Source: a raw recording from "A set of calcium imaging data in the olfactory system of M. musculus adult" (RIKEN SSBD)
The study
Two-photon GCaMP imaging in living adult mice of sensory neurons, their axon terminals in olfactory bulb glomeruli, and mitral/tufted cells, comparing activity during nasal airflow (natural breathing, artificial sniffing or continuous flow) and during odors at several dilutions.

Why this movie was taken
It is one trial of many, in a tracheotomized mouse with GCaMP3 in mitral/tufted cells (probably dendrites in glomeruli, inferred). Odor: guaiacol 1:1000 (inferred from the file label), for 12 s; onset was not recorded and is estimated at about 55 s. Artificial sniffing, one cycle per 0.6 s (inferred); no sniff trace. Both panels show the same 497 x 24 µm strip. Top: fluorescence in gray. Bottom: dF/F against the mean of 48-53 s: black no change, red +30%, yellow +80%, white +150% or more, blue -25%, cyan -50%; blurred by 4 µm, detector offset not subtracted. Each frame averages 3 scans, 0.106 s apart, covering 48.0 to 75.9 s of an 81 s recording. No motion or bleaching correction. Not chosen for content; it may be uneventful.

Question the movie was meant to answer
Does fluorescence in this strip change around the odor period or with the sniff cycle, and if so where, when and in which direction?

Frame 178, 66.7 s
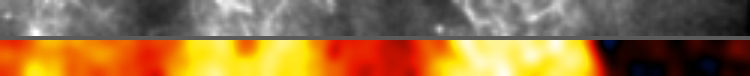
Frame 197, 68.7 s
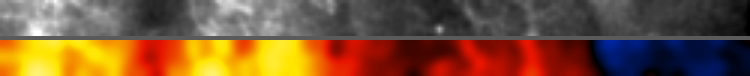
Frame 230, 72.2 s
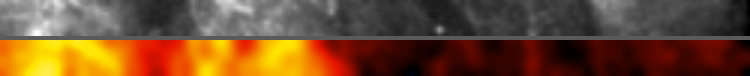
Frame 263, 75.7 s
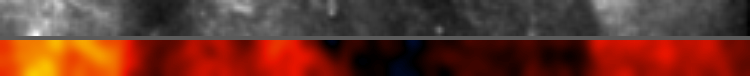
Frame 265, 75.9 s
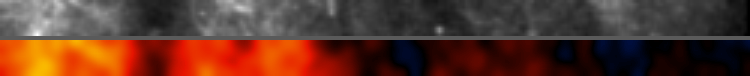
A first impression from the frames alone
The sniff phase of the left tufts shifts by about half a cycle after the odor, as if residual odor were washed out rather than delivered by each sniff. In the measurements recorded in the notes, the left tufts peak with the far-end tufts during odor, but about 0.3 s after them once the small rhythm returns in the tail. The last frames show the opposition directly: from 75.7 to 75.9 s the far end falls while the left tufts rise. A shrinking remnant of the odor volley should keep its phase. Inference: during odor each inhalation brings guaiacol in, but afterwards clean air could dilute guaiacol desorbing from the mucosa, so concentration would peak between sniffs and reverse the phase. A late-firing cell population left after an early one stops, or inhibition by airflow-driven glomeruli, could give the same result.

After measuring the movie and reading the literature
Smell-cell rhythm flips after the odor ends
In one strip of one mouse's olfactory bulb, a group of nerve-cell endings brightened with every artificial sniff during a smell but dimmed with every sniff in the seconds after it ended (40 of 40 sniffs, four recordings); why it flips is untested.

What could not be tested comes first: no sensory-terminal, clean-air, inhibition-block or other-odor recording was available, so the cause stays open, and everything below concerns one strip, one odor and presumably one mouse.

Mitral and tufted cells follow the sniff rhythm. Here air was drawn through the nose every 0.6 s. The far end of the strip follows it throughout. The tufts left of the middle follow it weakly before odor and strongly during it. After odor they reverse. Fitting every sniff singly, the left tufts carried the reversed sign in 0 of 46 sniffs before odor, 0 of 68 during odor and 40 of 40 in the tail, over 4 of 4 trials; the far end and the right tufts reversed in 0 of 40. The shift is 0.42-0.46 of a cycle in the main movie against an unmoved clock. Subtracting the pre-odor rhythm enlarges it. Averaging of three scans, the dF/F baseline, lateral motion and saturation do not account for it; axial motion was not measured.

The cause is inference. The tail wave rises slowly and falls fast (+60 ms, 95% CI 20 to 80), opposite to the same tufts during odor (-80 ms), as if each sniff dented ongoing activity. The leftmost tufts, whose activity builds slowly, dent with 44 of 44 sniffs late in odor delivery, when clean-air washout does not apply simply. I therefore favour sniff-locked suppression of lingering activity, at about 47%.

Several results go against me. Simulation shows that shape cannot separate inhibition from a brief loss of input, or from a long burst with a short pause. Template matching failed its control in 1 of 4 movies and was dropped. The dips grow while activity falls only until about 16-17.5 s after onset, then shrink with it, as dilution would predict. The leftmost dips are not larger after odor although activity and far-end rhythm are. The right tufts' failure to reverse is weak evidence, since they keep little residual activity. Washout (28%) and a late-firing population (21%) remain open.

The nearest paper I opened, PMC6597857, shows mitral and tufted cells dipping with inhalation of odor or clean air, visible only when ongoing activity is high. PMC13066794 shows inverted post-odor patterns across glomeruli, in amplitude. PMC8059884 finds that suppression usually comes with reduced input, while PMC8578712 finds it survives GABA-B block. What remains as new, in the passages read, is a switch of one region from in-phase to reversed sniff locking at odor offset. The probable source, Iwata et al. 2017, could not be opened and may already plot it.

The deciding tests are terminals imaged in the same trial, airflow stopped after offset, inhibition blocked, and a poorly sorbed odor.

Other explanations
1. Washout or dilution of residual guaiacol by each clean inhalation (about 28%). For: predicts dips at inhalation and lingering activity; incomplete odor clearance is recognised (PMC6597857); reduced glutamate accompanies suppression; late in the tail, dips shrink as the level falls in 4 of 4. Against: leftmost tufts reversed during delivery, 44 of 44; right tufts, strongly driven, 0 of 40 reversed, though they keep little residual activity; early in the tail, dips grow as the level falls, which indicator saturation could explain. Not excluded.
2. Late-firing population or late sensory input, unmasked at offset (about 21%). For: the leftmost tufts show late phase exists nearby; a burst longer than half a cycle gives the observed shape (inference). Against: brief late bursts would give the opposite shape; odor and tail maps match (r = 0.96), though neuropil cannot separate intermingled cells.
3. Motion, focus, stray light, processing (about 4%). Against: 0 of 40 reversed in two other regions of the same frames, subtraction enlarges the effect, small lateral motion. Axial motion was not measured.

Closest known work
Nearest: PMC6597857 (opened by passages). Same: under artificial inhalation, mitral/tufted calcium dips with each inhalation of odor or clean air, visible only when ongoing activity is high. Differs: 0.25 Hz inhalations, sparse individual cells. Left as new, as far as the passages read show: one glomerular region switching from in-phase excitation to reversed modulation at odor offset, with the same sniff clock.
PMC13066794 (opened by passages): persistent post-odor activity anticorrelated with the odor response across glomeruli; concerns amplitude, not sniff phase, in the passages read.
PMC8059884 (opened by passages): MT suppression with reduced glutamate; slow and tonic input. Bears against purely postsynaptic inhibition.
PMC8578712 (opened by passages): suppression persists after GABA-B block.
PMC7378796 (opened by passages): odor-period phase shift in putative mitral cells.
PMC5179112, PMC3027679, PMC3610170 (opened by passages): respiration-driven inhibition, airflow and sniff effects; no such reversal in passages read.

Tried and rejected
Rejected: reference clock shift; far-end or neuropil contamination (subtraction enlarges or preserves the effect); lateral motion; noise; a shrinking in-phase remnant (0 of 40 in-phase sniffs).
Weakened by me on recheck: (a) template matching, where the inverted far-end wave fitted the tail better in 4 of 4, failed its control, because the pre-odor left tufts, which are in phase, also fitted the inverted template better in 1 of 4 (other2, 0.994 against 0.990); it is no longer used as evidence. (b) 'Dips grow while activity falls' holds only to about 16-17.5 s after onset. (c) The shape argument cannot separate inhibition from brief loss of input.
Mid strip: small, phase inconsistent between movies; not used. Apparent 0.7-0.8 um shift in the right window before and after odor probably reflects the far-end intensity rhythm at its border; not proven. Return to the in-phase rhythm: not testable, movies end at 75.9 s.
Processing: each frame averages 3 scans (0.106 s), 5.7 frames per 0.6 s sniff, so no aliasing; simulation with this averaging recovers the sign of the asymmetry for brief events. The dF/F baseline rescales but cannot flip phase; gamma is monotonic and was undone. Excerpting hides the end of the recovery. Projection or averaging could not have produced the reversal; neuropil averaging can hide separate cells.

